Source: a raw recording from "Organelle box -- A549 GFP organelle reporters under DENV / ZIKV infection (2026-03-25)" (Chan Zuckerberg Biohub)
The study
Live A549 human lung adenocarcinoma cells, each well carrying one GFP-tagged organelle marker, were imaged in 3D every 6 hours on a spinning-disk confocal under four conditions: two uninfected replicate wells, Dengue virus and Zika virus.

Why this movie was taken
It is one field of uninfected control well B3, one of 15 control fields with this marker, collected for comparison with the infected wells. Nobody chose it for what it shows, and it may be uneventful. Left panel: GFP-tagged ACTB, a marker for the actin cytoskeleton, as a maximum projection that may not span the whole cell depth, reduced in size, gamma 0.7, fixed contrast; the brightest parts can saturate. Right panel: label-free phase reconstructed from brightfield, one plane. The virtual-stain channels are not shown. There are four frames, at 0, 6, 12 and 18 h after the first frame; 0.353 µm per pixel. Bleaching, drift and focus are not corrected. Cells can move, divide or detach unseen between frames. Fields of one well may overlap and are not independent replicates.

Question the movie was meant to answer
In uninfected cells, what happens over 18 h to cell number, shape and arrangement and to the ACTB signal, if anything?

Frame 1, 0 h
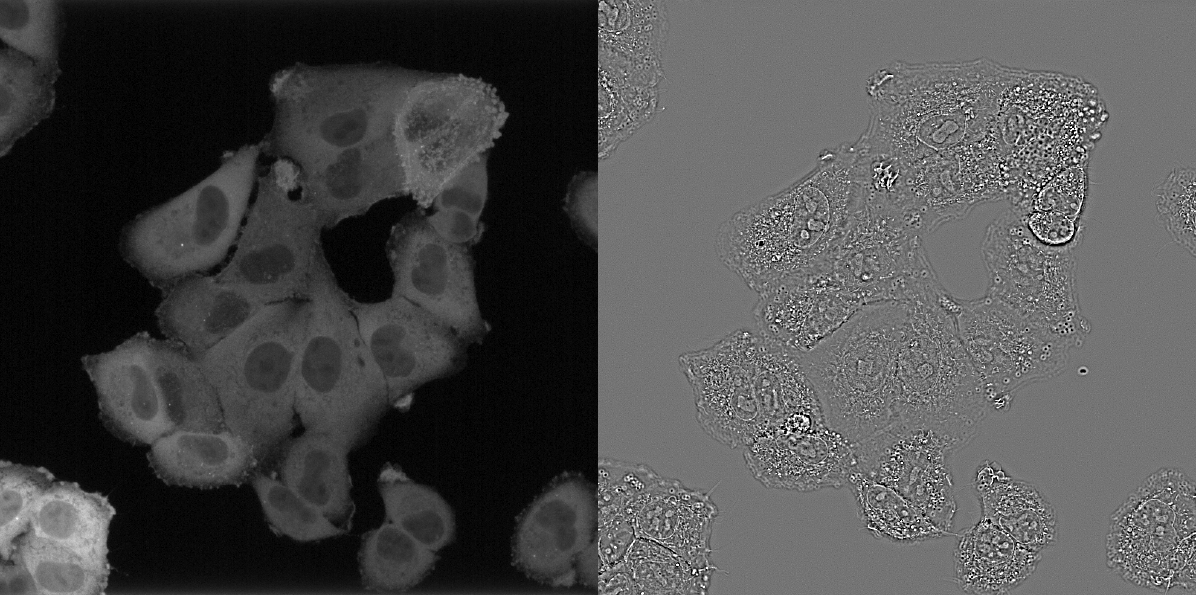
These A549 cells are lung carcinoma cells of alveolar type II-like origin that grow as adherent epithelial islands, and actin sets their shape. In such cells, monomers polymerise at the cortex and leading edge to drive ruffles and spikes, while myosin-bound filaments supply tension and cell-cell junctions transmit it. GFP-ACTB reports both monomer and filament, so a diffuse glow does not mean actin is missing. This uninfected well sets the baseline of growth, movement and actin change against which Dengue and Zika effects will be judged.

The cells are now spread and subconfluent: one loose island of somewhat under twenty cells surrounds a cell-free gap, with smaller groups nearby and ample free substrate. ACTB fills the cytoplasm and is dimmer over the nuclei, with fine ruffles and short spikes along free edges but few distinct stress fibres, suggesting that much of the tagged actin is unpolymerised or in meshwork too fine to resolve. The cells in one corner group are far brighter, probably through higher expression or greater thickness. One cell at the island's upper edge has a strong, knobbly ACTB rim, consistent with vigorous ruffling or blebbing; a single frame cannot say whether it is healthy. Beside it, a compact, sharply outlined pair in phase could be recent daughters or poorly spread cells. No cell is clearly in mitosis.

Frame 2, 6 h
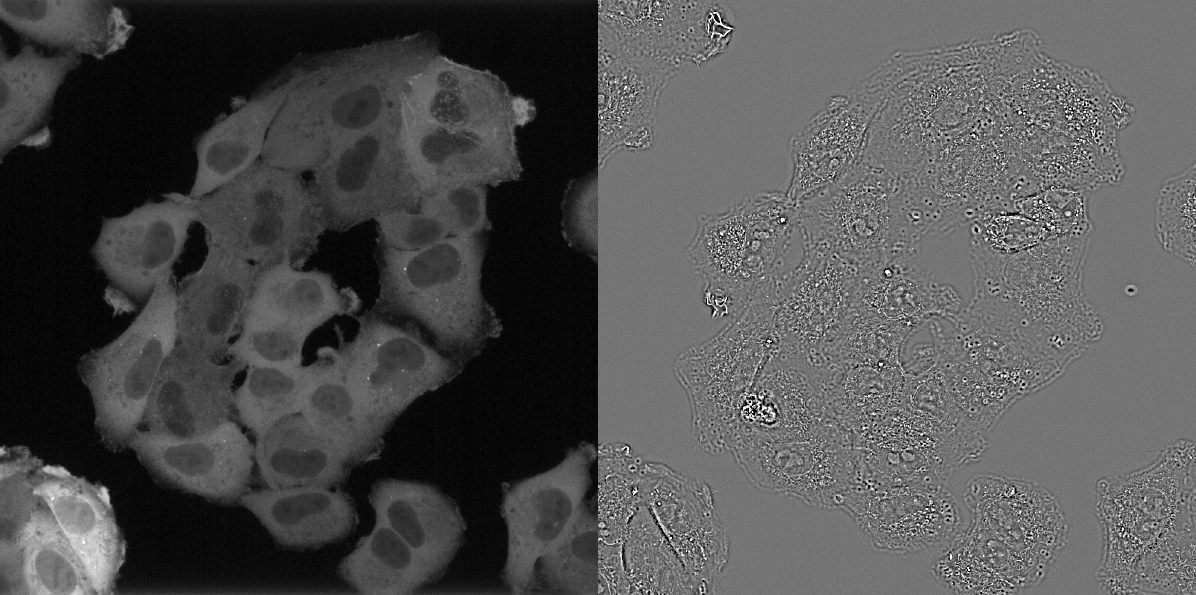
The island is growing and rearranging, with about three more nuclei than at 0 h. Where two broad, flat cells with large round nuclei (roughly 200 µm² each) lay at its centre, there are now four smaller nuclei (about 100–130 µm²) in two close pairs, within compact cells. Both large cells probably divided and their daughters are still respreading, though mitosis was not seen and neighbours may have moved in. Both pairs have brighter ACTB than the two flat cells had, more likely because rounder cells are thicker than because they make more actin. At the upper outer edge, two cells with smaller nuclei and matching ACTB brightness now stand where one bright, large cell was, so a third division is likely.

The central gap persists but has shrunk, from about 800 to 560 µm², while two gaps of about 150 µm² and a few smaller ones have opened, as expected when cells pull in or crawl apart faster than neighbours can fill the space. ACTB-rich ruffles reach into them and along the outer edge, consistent with active lamellipodia, while stress fibres remain scarce.

The cell with the knobbly rim has apparently stayed attached and smoothed, leaving one edge ruffle, which favours reversible surface activity over death. Its nucleus is lobed or double. The compact pair remains together and is flatter, fitting gradual spreading.

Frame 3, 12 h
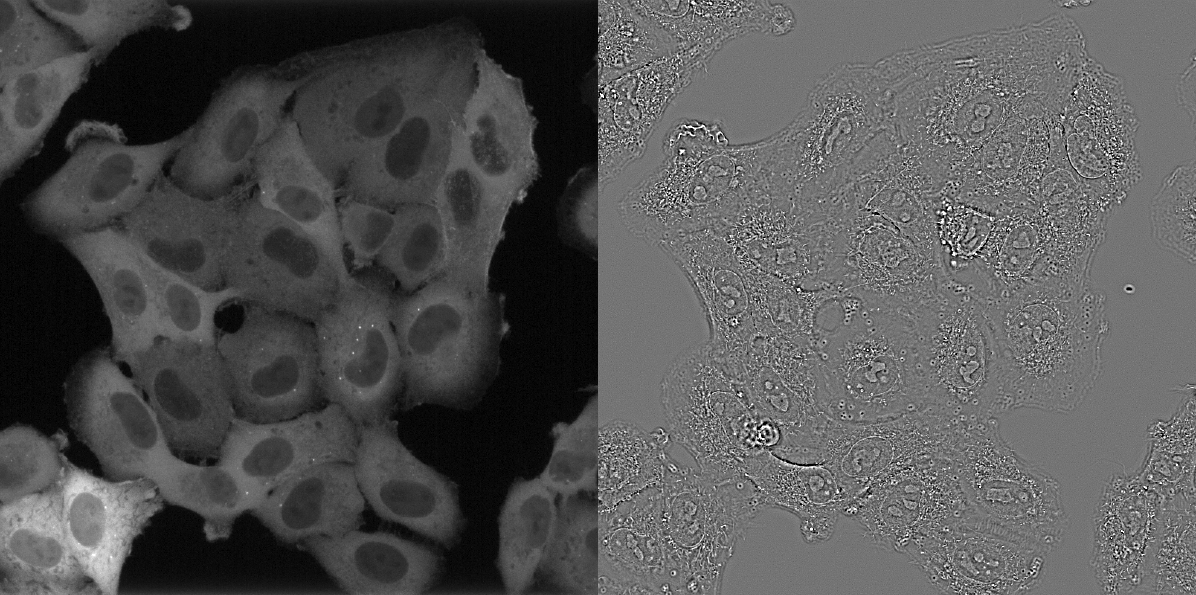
The island is consolidating: its cells have spread and moved together to close the large central gap. One member of the former compact pair has probably shifted about 15 µm into that space, and only a patch of thin, ACTB-poor cytoplasm marks it. A separate small hole of about 85 µm² lies on the other side of the island's middle. Nuclear number is about the same as at 6 h, once the two-nucleus group that has joined at the lower edge is included, so spreading and migration probably did more of the closing than division. The compact central pairs are no longer recognisable. Flatter cells with larger nuclei occupy that area, as expected if daughters respread, but six hours is too long to trace each cell.

A smooth, concave free margin suggests a contractile edge under tension, while a curled ACTB-rich ruffle on the next cell along shows that protrusion continues. Beside that margin, two smaller nuclei share similarly bright cytoplasm, as bright as the compact pairs at 6 h, so they may be recent sisters or a binucleate cell. The formerly knobbly cell now shows two nuclei with no visible border between them, so it is probably binucleate. The pair member in the former gap remains poorly spread. A few cells carry bright ACTB puncta, as at least one did at 6 h, possibly actin-coated vesicles or small aggregates; overall ACTB stays diffuse, with few stress fibres.

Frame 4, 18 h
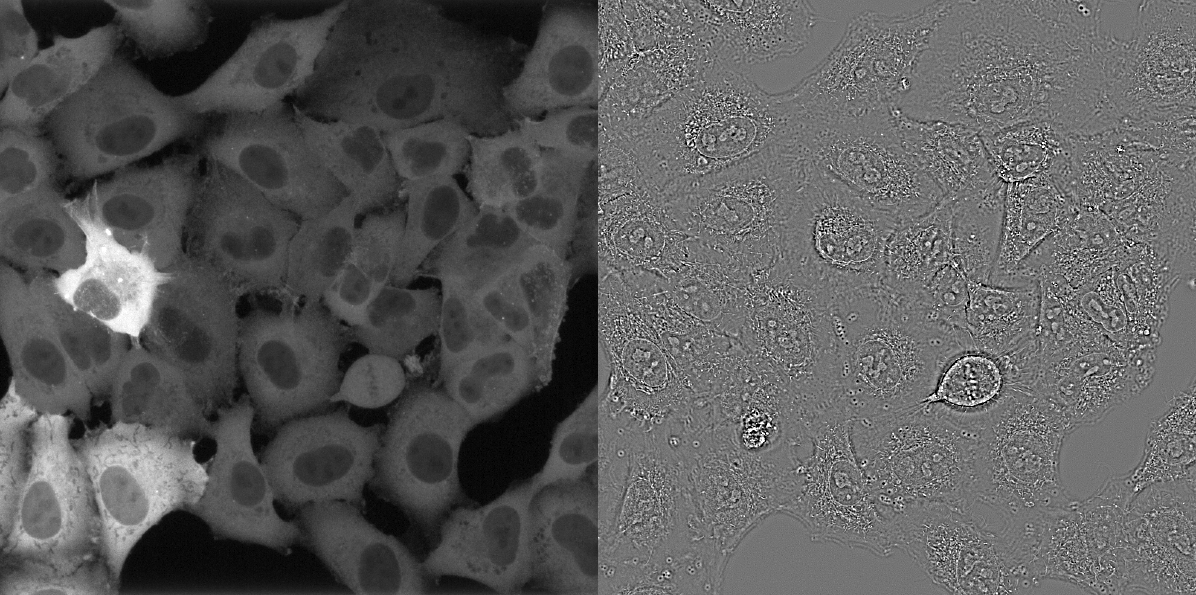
The culture is moving from separate islands toward a near-confluent sheet, with cells now covering over 80% of the field against about 65% at 12 h. Visible nuclei rise from about 32 to a little over 40, and spreading cells now join the central island to its neighbours, leaving smaller gaps, some crossed by fine ACTB strands. The largest change is beside the former concave margin, where about five cells now occupy substrate that was bare. Migration, some of it probably from outside the field, and division both likely contribute. Six hours is too long to assign most cells to parents.

One cell gives direct evidence of cycling: it has rounded, lost its dark nuclear outline, and shows a narrow central band that is faintly dark in ACTB and distinct in phase, consistent with metaphase chromosomes. Its pointed tail is probably residual adhesion.

Among the cells on that newly filled ground is a very bright ACTB cell with spiky edges, which has probably crawled in from beyond the field or from the bright corner group. Phase shows no matching rounded cell, so high tagged-actin expression explains it better than thickness; its spikes could be filopodia or retraction fibres. In the bright corner cells, thread-like dark spaces, already visible at 12 h, are probably organelles, such as mitochondria, excluding cytosolic ACTB. Elsewhere ACTB stays diffuse, with no culture-wide change.

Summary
A549 cells form epithelial islands by coupling actin-driven edge protrusion and contractility with adhesion and division. GFP-ACTB reports filaments and monomers together, so its mostly diffuse glow need not mean that actin structures are absent. At 0 h, a loose island surrounded a cell-free gap, ruffles and spikes edged its free borders, and one cell had a knobbly ACTB rim. By 6 h that rim had apparently smoothed, and two close pairs of small nuclei occupied the island's centre, probably daughters of the two large cells there earlier; a bright cell at the outer edge had probably divided too. Ruffles persisted, and the main gap shrank while smaller gaps opened. By 12 h, spreading and movement had closed the main gap with little change in the island's own nuclear number, a separate small hole remained, and a concave free margin suggested tension. By 18 h, visible nuclei had risen to a little over 40, cells had filled the bare ground beside that margin, the islands had joined into a near-confluent sheet, and one rounded cell looked to be in metaphase. Stress fibres stayed scarce throughout.

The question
The movie answers this partly. Visible nuclei, including partial cells at the edges, rise from about 26 at 0 h to about 30 at 6 h, 32 at 12 h and a little over 40 at 18 h. The metaphase-like cell at 18 h supports proliferation, but the field is open, so division and migration cannot be separated. Shape and arrangement are clearer: cells cover roughly 43%, 52%, 65% and 84% of the field in turn, the main gap shrinks from about 800 to 560 µm² by 6 h and closes by 12 h, and islands merge by 18 h. ACTB stays mostly diffuse in all four frames; its median level over the cells varies by only about 10% with no trend, and the bright cells at 18 h reflect local differences. I saw no clear death, but detachment could be missed. One field cannot define the control range.

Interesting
1. Some cells have lobed or multiple nuclear outlines, notably the formerly knobbly cell at 6 and 12 h and cells on the right at 18 h. This could reflect failed cytokinesis or aneuploidy, or simply overlapping cells. I am moderately sure of the shapes, not the cause. DNA and membrane labels with imaging every 5–10 minutes would test it.

2. ACTB brightness differs greatly between neighbours. The corner group is bright throughout, and a spiky, very bright cell appears at 18 h. Another field of the same well has equally bright, spiky cells among dim neighbours from its first frame, so unequal tag expression is likely; arrival rather than induction of the new cell is less certain. Tracking, with quantification of tagged and total actin per cell, would show whether high expression alters protrusion or motility.

3. A compact granular body persists in phase in the lower-left part of the island in all four frames, without an obvious ACTB counterpart. It could be an engulfed apoptotic remnant or debris on top. I am fairly confident it persists, but not of its identity. Z-stacks with membrane, DNA and lysosome dyes would distinguish these.

